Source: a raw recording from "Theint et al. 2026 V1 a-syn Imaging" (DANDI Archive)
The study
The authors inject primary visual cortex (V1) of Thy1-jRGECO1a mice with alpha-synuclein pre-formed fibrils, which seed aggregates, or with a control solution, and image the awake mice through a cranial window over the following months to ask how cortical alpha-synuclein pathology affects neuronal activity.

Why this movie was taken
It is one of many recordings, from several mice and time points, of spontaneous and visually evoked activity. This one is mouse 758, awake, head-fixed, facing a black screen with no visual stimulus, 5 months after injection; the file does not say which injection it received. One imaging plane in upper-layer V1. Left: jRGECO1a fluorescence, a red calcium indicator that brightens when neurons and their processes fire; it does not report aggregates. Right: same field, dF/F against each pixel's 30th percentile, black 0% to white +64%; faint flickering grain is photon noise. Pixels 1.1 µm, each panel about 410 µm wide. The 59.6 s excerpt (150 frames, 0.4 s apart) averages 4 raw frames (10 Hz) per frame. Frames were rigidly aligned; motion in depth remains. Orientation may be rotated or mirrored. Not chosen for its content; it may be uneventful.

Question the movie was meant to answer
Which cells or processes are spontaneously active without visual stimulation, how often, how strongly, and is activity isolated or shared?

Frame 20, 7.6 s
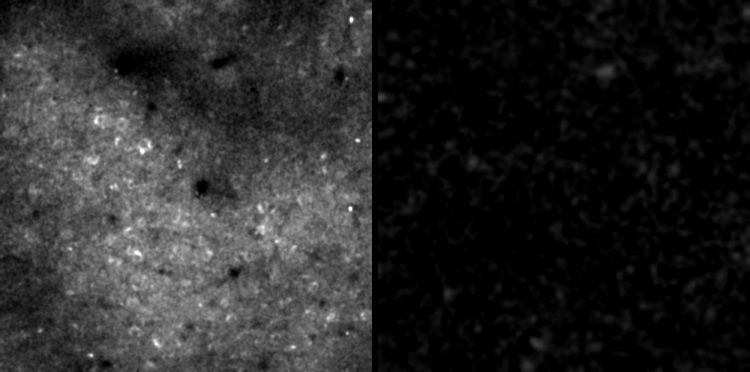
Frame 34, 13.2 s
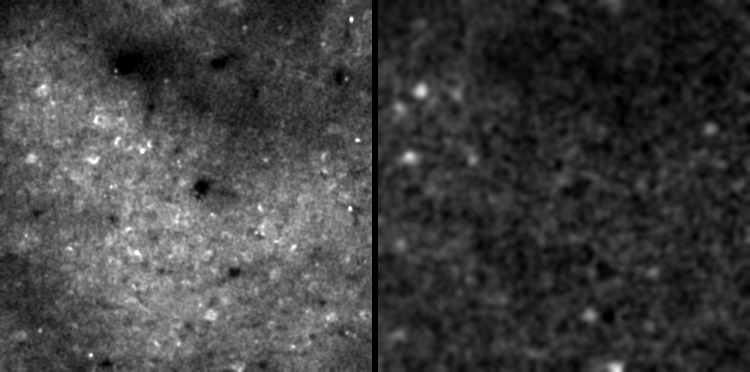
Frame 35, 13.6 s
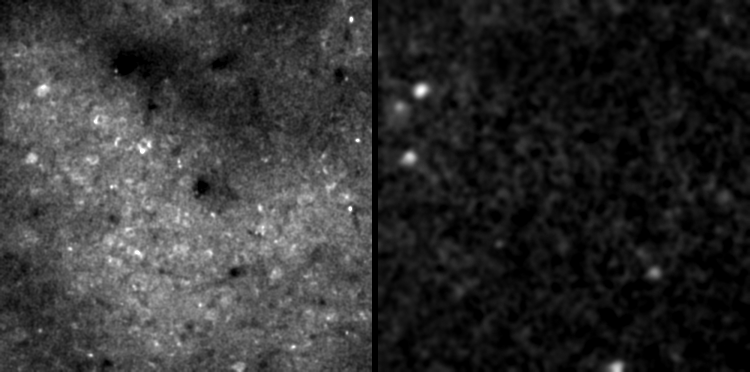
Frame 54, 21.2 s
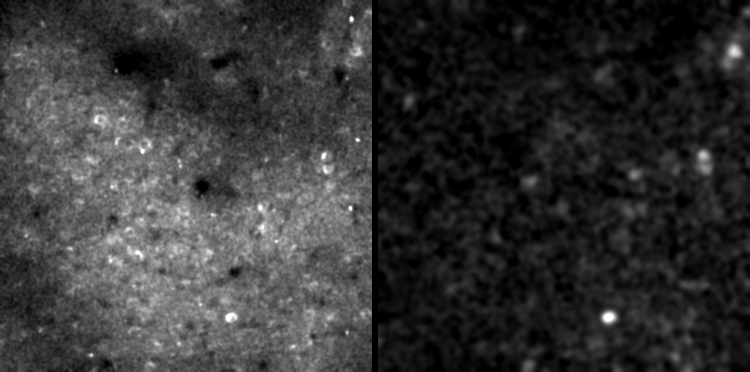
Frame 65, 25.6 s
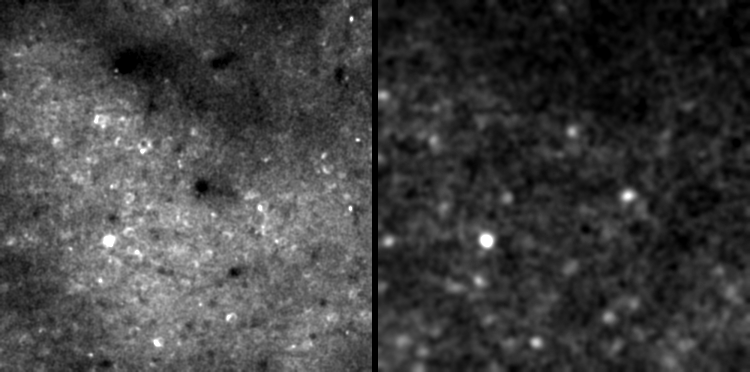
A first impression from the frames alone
The same spread-out group of neurons fires together six times in 48 s with nothing on the screen. Seen in frames: these cells brighten together at 6.8, 18.4, 27.2–27.6, 35.2, 42.0 and 47.2–48.4 s, usually with raised neuropil, and largely while the tissue texture is stable. Inactive cells lie between the members, so simple optical spread does not explain the grouping. Established knowledge: ensembles that recur in spontaneous V1 activity have been described. Inference: a dedicated recurrent ensemble, or cells that share strong sensitivity to arousal. The recurrence is the firm part; the cause is open, and unknown injection status prevents any link to pathology.

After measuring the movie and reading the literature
Scattered visual-cortex neurons repeatedly fire together without a stimulus
In one awake mouse facing a black screen, three scattered neurons and a fourth bright structure lit up together in all seven counted brightenings within 42 seconds, joined each time by a varying minority of other cells; the cause was not tested, and repeating groups of this kind are already well described.

What cannot be tested here comes first. There is no pupil, running or face signal, no photostimulation, and only 60 of the recording's 300 seconds, so the cause of the synchrony is open and its persistence through the session is unknown. The mouse's injection is unknown, so no link to pathology is possible.

What is seen: three ring-shaped neurons and one streak-like structure at the lower margin, 94-225 µm apart, brightened together in 7 of 7 counted peaks between 6.8 and 48.4 s. After removing field-wide signal, all four still exceeded threshold in 3 of 7 peaks and three of four in the rest. The three clear neurons alone gave 11 joint frames against 0.66 expected, and 5 against 0.27 after that removal. The reader's own refutation therefore fails: mean correlation stays at 0.60, against a shuffle limit of 0.16.

Those cells were picked for looking synchronous, so I tested blindly. Groups chosen in one half of the clip correlated at 0.27 and 0.35 in the other, above random groups; before the late motion, one direction passed and one just failed. Predicting who joins a left-out event worked in 5 of 6 events, with 3-12 of 16 predicted spots joining; it failed at 35 s.

Against a tight, exclusive ensemble: membership varies, members also fire apart (3-11 frames each), and some events recruit only two of the four. Against a broad arousal wave: the remaining spots are at baseline at most events, and neuropil is raised only at some. I lean towards shared input to especially sensitive cells (55%), with a connected ensemble close behind (35%).

Processing is an unlikely source. Averaging four 10 Hz frames can make activity up to 0.4 s apart look simultaneous, so sequence is unresolved, but it cannot make distant cells coincide repeatedly. One optical plane was imaged, without depth projection. The excerpt limits the count of events. Alignment leaves depth motion, and three peaks show small texture dips; yet correlation is 0.57-0.65 in the early and steadiest frames, landmarks do not follow the group, and the worst-focus frames yield no group peak.

The same cells could not be followed elsewhere. Weaker groups passed the whole-clip test in 2 of 5 other movies, both from this mouse, and in 1 of 5 when restricted to steady frames.

Recurring spontaneous ensembles in awake mouse V1, with the same shuffle controls and lasting weeks, are published (PMC8376248). The source paper could not be read. What is left as new is only this instance: a sound but ordinary finding.

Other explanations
Dedicated, recurrently connected ensemble: about 35%. For: selective membership, no general recruitment; coupling reproduces across halves, r 0.52 against shift 99th 0.38. Against: only 7 peaks, varied membership, members fire apart, event 89 fails the left-out test, one early held-out direction fails. Connectivity untested.

Motion or focus artefact: about 4%. Against: correlation persists with motion proxies regressed and in the steadiest frames; static landmarks do not follow the group (r -0.05 to 0.11); the worst-focus frames 142-150 give no group peak. For: small texture dips at three peaks; steady-half test retains one event.

Field-wide contamination or optical spread: about 2%. Against: a check regression; weakly coupled ROIs between members.

Same-neuron dendrites: about 4% as the sole explanation, about 15% for some members. For: streak at 311,371 and small spots. Against: three separate ring somata pass alone. Spots 314,286 and 326,286 are 13 µm apart and may share light.

Alpha-synuclein-related synchrony: untestable; injection status unknown.

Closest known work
Nearest: PMC8376248 (opened in passages): two-photon L2/3 mouse V1, awake, static blue screen; about 4.6 recurring ensembles per 5-min session, circular-shift surrogates, stable up to 46 days, locomotion correlation examined. Same: awake mouse V1, spontaneous, scattered co-active groups above surrogates. Differs: GCaMP6, multiplane, long recordings, no fibril model. Left as new: only this instance, in jRGECO1a data from a mouse of unknown injection status; no new principle.

PMC8643497 (opened in passages): striatal fibrils, somatosensory cortex; pairwise correlation raised during whisking, not in stationary epochs. Same: fibril model, calcium correlations. Differs: area, seeding site, indicator, behaviour monitored.

PMC13171287 (opened in passages): chorister/soloist continuum and cortical state in macaque V1/V4; supports the shared-drive reading; differs in species and method.

PMC4338011 (abstract only): spontaneous pairwise calcium correlations in mouse V1, awake and anaesthetised.

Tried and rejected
A check's ROI detection missed the lower-field neuron (index landed on 212,313) and regressed each cell's own annulus. In that version the quartet test contained the wrong cell; it gave 3 frames with at least 3 of 4 (p=0.002) at z>2.5 and none at z>3.5 (p=1). Discarded as mis-targeted; replaced by a check. A check crashed and was rerun as a check. An earlier remark that other ROIs join less than baseline (6-10% against 14%) came from selecting low-coupling ROIs; without that selection they are at baseline at most events. Members against others r=-0.73 is partly forced by regression and selection, and is not read as suppression. Focus, shift, sharpness, field-wide signal, proximity and the late movement episode were tested and rejected as full explanations. Recruitment order was not assessed.

